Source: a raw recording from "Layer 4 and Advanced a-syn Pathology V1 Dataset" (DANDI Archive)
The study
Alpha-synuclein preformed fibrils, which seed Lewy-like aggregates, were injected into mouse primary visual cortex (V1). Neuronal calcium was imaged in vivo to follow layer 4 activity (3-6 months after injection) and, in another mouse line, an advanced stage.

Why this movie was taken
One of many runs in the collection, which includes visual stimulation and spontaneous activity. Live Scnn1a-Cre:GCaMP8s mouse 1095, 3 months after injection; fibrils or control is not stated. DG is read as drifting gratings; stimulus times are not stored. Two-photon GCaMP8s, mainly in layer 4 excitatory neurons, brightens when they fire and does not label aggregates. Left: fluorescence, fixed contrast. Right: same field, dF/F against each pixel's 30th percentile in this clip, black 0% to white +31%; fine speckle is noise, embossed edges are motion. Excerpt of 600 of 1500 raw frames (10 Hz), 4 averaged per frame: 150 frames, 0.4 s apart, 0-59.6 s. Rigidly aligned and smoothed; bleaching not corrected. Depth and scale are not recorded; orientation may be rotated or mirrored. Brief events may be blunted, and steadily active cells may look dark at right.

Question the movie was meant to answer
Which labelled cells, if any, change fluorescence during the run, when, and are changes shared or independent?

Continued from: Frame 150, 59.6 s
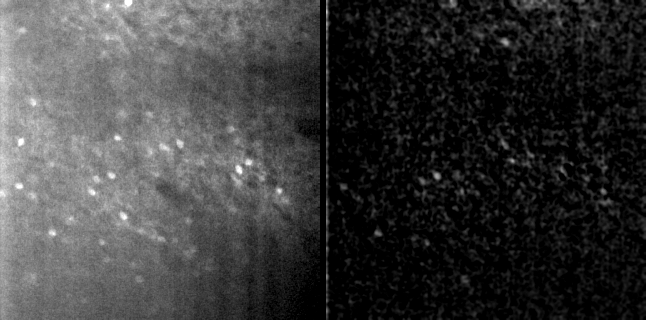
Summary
Layer 4 excitatory neurons take thalamic and local input and signal by spiking; calcium enters with the spikes, GCaMP8s brightens, and the signal falls as calcium is cleared. Here, small and changing sets of neurons produced transients over 59.6 s: about 40 were clearly active at least once, usually fewer than two at a time and at most about seven. A second neuron flared at 3.6 s and again at 14.8-16.4 s. The middle neuron fired at 7.6, 12.8, 16.0, 20.0, 23.6 and 56.4 s and was active around 32 s. A previously quiet neuron held its signal from 26.4 to 27.6 s. Activity was densest from about 31 to 40 s, when neurons beyond and around the bright pair fired and an edge soma stayed raised or re-fired until about 42 s. The brighter soma of the pair fired at 43.6-45.6 s; its partner at 18.4-19.2 and 50.8 s. The whole field also rose and fell repeatedly, within about 15%. Except near 25-40 s, when the tissue moved, these swings came without clear blur and were stronger in tissue around the cells than in a vessel shadow or the dark corner. That favours shared neuropil activity, with changes in light possible.

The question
The movie answers this largely. Labelled neurons do change fluorescence, most clearly at 3.6, 12.8-13.2, 15.2, 20.0, 24.0, 26.8, 36.0, 38.4, 39.6 and 44.0-44.8 s, when single somata stand 20-50% above their surroundings. Adjacent cells often differ, so each transient is local. The timing is not fully independent: active cells bunch more than chance shifts of their traces predict, also outside the period of motion, and more are active when the field is bright. Bunching at 7.6, 16.0-16.8 and 32-33 s is compatible with partly shared input. A spontaneous run from the same mouse shows bunching too, so it is not proof of a grating response. In other work, neuropil in mouse V1 layer 2/3 is highly coherent over at least 200 um (PMC5519560). Weak events at 33-38 s are uncertain because the image shifts and softens. Without stimulus times, treatment or a control, the clip cannot show grating responses or an effect of fibrils.

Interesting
The neuron below the middle one was active with it near 8.0, 16.8, 24.0 and 32.4 s, alone at 4.0 s, and silent when the middle one fired at 13.2 and 20.0 s. They may share some input without being tightly coupled. Confidence is moderate for the loose pairing and low for its cause; longer recordings with known grating times could separate shared tuning from correlated variability, and paired recordings could test a connection.

The two bright-pair somata had their strongest events at different times, about 18.8 and 50.8 s in one and 44-45 s in the other. Close layer 4 neurons may differ in tuning or excitability. I am fairly sure the events differ, but not why; repeated orientations with motion-corrected, neuropil-subtracted traces would test tuning.

Transients lasted from about a second to several seconds, and some resting-bright somata still produced them. This could reflect spike number, calcium handling or indicator level, and argues that those somata are not simply inactive, filled cells. Confidence is moderate for the differences and low for the cause. Full-rate imaging with cell-attached recording would relate spikes to decay, and matched phospho-synuclein staining would show whether resting-bright or slow cells carry aggregates.

